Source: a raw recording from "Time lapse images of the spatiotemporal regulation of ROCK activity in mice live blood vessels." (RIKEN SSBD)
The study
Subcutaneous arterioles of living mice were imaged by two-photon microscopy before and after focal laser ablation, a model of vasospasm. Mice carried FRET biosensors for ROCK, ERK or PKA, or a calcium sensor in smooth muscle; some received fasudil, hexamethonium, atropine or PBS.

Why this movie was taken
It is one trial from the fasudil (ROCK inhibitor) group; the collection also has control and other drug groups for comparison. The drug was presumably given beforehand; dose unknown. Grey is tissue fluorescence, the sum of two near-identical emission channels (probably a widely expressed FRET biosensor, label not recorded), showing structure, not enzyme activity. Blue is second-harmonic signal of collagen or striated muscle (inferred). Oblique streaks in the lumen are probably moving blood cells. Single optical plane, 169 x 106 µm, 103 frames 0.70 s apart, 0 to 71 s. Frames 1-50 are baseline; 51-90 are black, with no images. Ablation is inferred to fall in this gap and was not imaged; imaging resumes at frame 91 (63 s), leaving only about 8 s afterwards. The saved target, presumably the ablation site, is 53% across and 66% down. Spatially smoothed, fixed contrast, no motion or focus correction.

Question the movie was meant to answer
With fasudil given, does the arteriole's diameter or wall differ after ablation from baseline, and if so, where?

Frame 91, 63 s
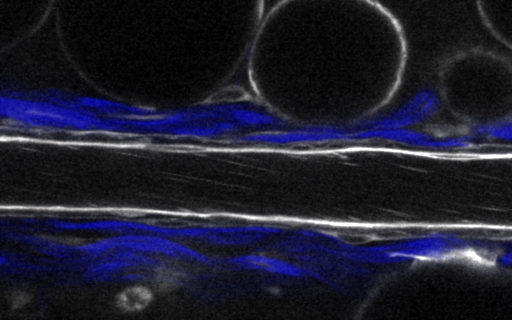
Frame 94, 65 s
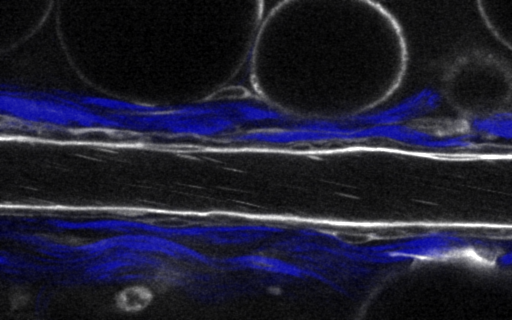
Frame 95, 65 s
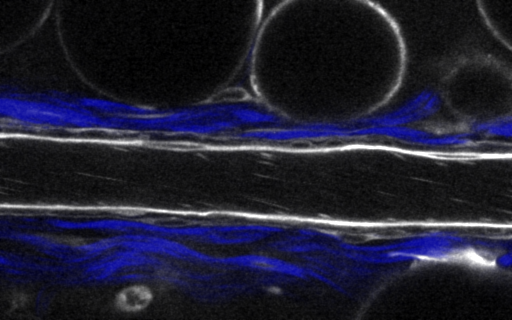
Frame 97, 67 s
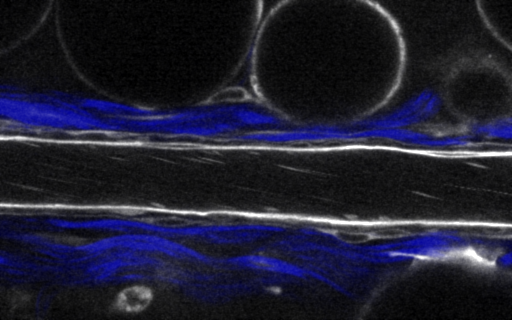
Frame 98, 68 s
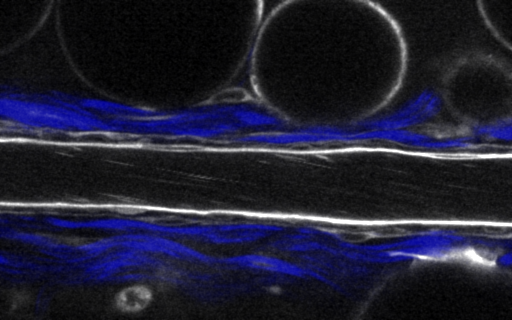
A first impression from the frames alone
Diffuse widening of about 10% after the pause, fading within about 7 s, instead of spasm. Seen: when imaging resumes at 63 s the lumen is about 2 µm wider along the whole segment. Both walls have moved out, and the change is beyond the baseline wobble of about 1 µm. Calibre is back to baseline by 71 s. Inference: this could be the tail of an unseen response such as endothelial or nerve-mediated dilation, reactive hyperaemia after a brief stop in flow, a pressure change, or one phase of vasomotion. It is not centred on the target, so a conducted or systemic cause is more natural than local damage. Depth alone is a poor explanation, because a round vessel would need a shift of several micrometres while the round cell and adipocyte outlines stay recognisable. Only one trial is shown and the onset was not imaged.

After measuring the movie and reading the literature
Artery briefly wider after an unseen laser step
In one film of one mouse given a Rho-kinase blocker, a small artery looked about 12% wider along the whole view when filming resumed after the presumed laser injury, and was back to its starting width 8 seconds later; no wound is visible at the marked target and the cause is untested.

Three tests that the claim of a laser-evoked response needs cannot be run: a sham pause, a second fasudil trial and a volume. What follows is one event in one vessel.

When imaging resumes at 63 s the lumen is wider along its whole visible length. In 3 of 3 stripe-free frames, 91-93, every column exceeds the maximum of 23 stripe-free baseline frames: 20.6 against 18.44 ± 0.22 µm, a gain of 2.2 µm or 12%. By 71 s it is 18.3 µm. There is no maximum at the saved target.

Much of the apparent wobble in this movie is scan distortion. A band of tissue displaced 3-6 px, probably a breath nearly in step with the scan, creeps through the rows and crosses one wall at a time. It fakes most of the narrowing at frames 23-33 and the second peak at 95-97. In frames 91-93 it lies over the fat cells, and similar baseline frames show no wall shift. The lower wall is clear of it after the pause and returns smoothly over about 5.6 s. The upper wall moved less and is unreliable in frames 94-102.

A change of focal plane would need at least 4.6 µm, and most distant tissue matches baseline planes. But that test is weak: it had no depth control and missed breath-displaced frames. A sheath cell in 3 of 3 post-pause frames, and a fat cell in 2 of 3, matched worse than in any clean baseline frame. I put a real calibre change at about 75% and a focus shift at 20%.

The meaning is less secure. In 3 of 3 other ablation movies opened, control and hexamethonium, the vessel constricts and a gap or scar appears at or near the target. Here the target wall matches its former self at 0.994, against 0.49-0.69. Ablation may not have worked in this plane, so dilation 'instead of spasm' is not shown. Calibre had also begun to rise before the pause; against the last baseline frame the gain is about 1.6 µm. Blood-cell streaks weakly suggest slower cells, which does not favour hyperaemia.

A dilator response to laser exposure and a spontaneous or pressure-driven swing are about equally likely. The nearest result opened is conducted dilation in mouse cremaster arterioles, peaking in about 5 s and fading in 10-20 s (PMC12162255). What is left as new is a similar transient in one fasudil-treated arteriole. The source paper was not found. Repeated fasudil and sham trials, imaged in depth through the laser step with wall damage confirmed, would decide.

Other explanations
1. Spontaneous or systemic change (slow vasomotion, blood pressure, anaesthesia), about 35%. For: a rise of calibre in frames 45-50, before the pause; whole-segment change; no lesion. Against: stripe-free baseline excursions reach only 0.5 µm above the mean; but baseline lasts only 35 s. PMC4188025 reports vasomotion rarely under anaesthesia; anaesthesia is not stated in this record.
2. Depth or focus shift, about 20%. For: single plane, no focus correction, sheath cell and (2 of 3 frames) fat cell match worse than baseline, matching test has no depth control. Against: at least 4.6 µm needed; lower and right-hand patches unchanged in 3 of 3 frames; displacement confined to the vessel and its sheath.
3. Breathing stripe, about 5% as the whole explanation of frames 91-93. For: its tail may add to the top-wall shift. Against: it lies at about rows 74-92 then; frames 13-14 with the stripe at similar rows to frame 91 show no wall shift; the bottom wall is clear of it.
4. Reactive hyperaemia after a stop in flow or spasm in the gap is one form of the evoked case. Blood-cell streaks were slightly steeper in frames 91-97 (0.195 against 0.164, p=0.03 uncorrected), which suggests slower cells if slope is inverse to speed and does not favour high flow; noisy estimate.
5. Dilation unmasked by fasudil: untested, one movie.

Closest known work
Nearest: PMC12162255 (passages opened). A brief acetylcholine pulse to mouse cremaster arterioles gives dilation that spreads along the vessel, peaks after about 5 s and returns in 10-20 s. Same: transient, spread along the vessel, seconds-long. Differs: chemical stimulus, other tissue, known onset, no ROCK inhibitor. Left as new: only that a similar transient is seen after a presumed laser step in one fasudil-treated subcutaneous arteriole.
PMC4188025 (passages opened): two-photon mouse ear arterioles; vasomotion of 5-6 µm on about 35 µm in conscious mice, rarely seen under anaesthesia, abolished by hexamethonium. Same: uniform wall motion. Differs: repeated oscillation, no laser step.
PMC7187339 (passages opened): review of motion artefacts in intravital two-photon imaging, including intraframe raster distortion; not this movie.
PMC9481242 (not opened, search summary): optogenetic constriction of brain arterioles; opposite sign.
PMC7383902 (passages opened): FRET biosensor review; no arteriole or vasospasm passage found.

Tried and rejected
Spread of all baseline frames as noise estimate: inflated by the breathing stripe. Far-field matching as proof of constant focus: downgraded, because it did not flag breath-displaced frames and has no known depth shift to test it. Damage centred on the target: no local maximum, no visible lesion. Streak slope as flow speed: noisy, fits hit the limit in a check. First load of the other movies failed on image shape, repeated in a check. Positive control for calibre: a simple wall-peak measure recovers visible constriction, 19.9 to below 1 µm in control 190209 and 21.2 to about 3 µm in hexamethonium 200302, and shows large motion spikes in hexamethonium 190118. Control 190429 was judged from frames and kymograph only.

Processing: spatial smoothing is the same before and after and cannot create a 2 µm shift of both walls. Frames of this movie are not described as averaged. Dropped aborted scans could affect timing, not width within a frame. The single-plane excerpt and the black gap are the real limits: depth change and onset are invisible.

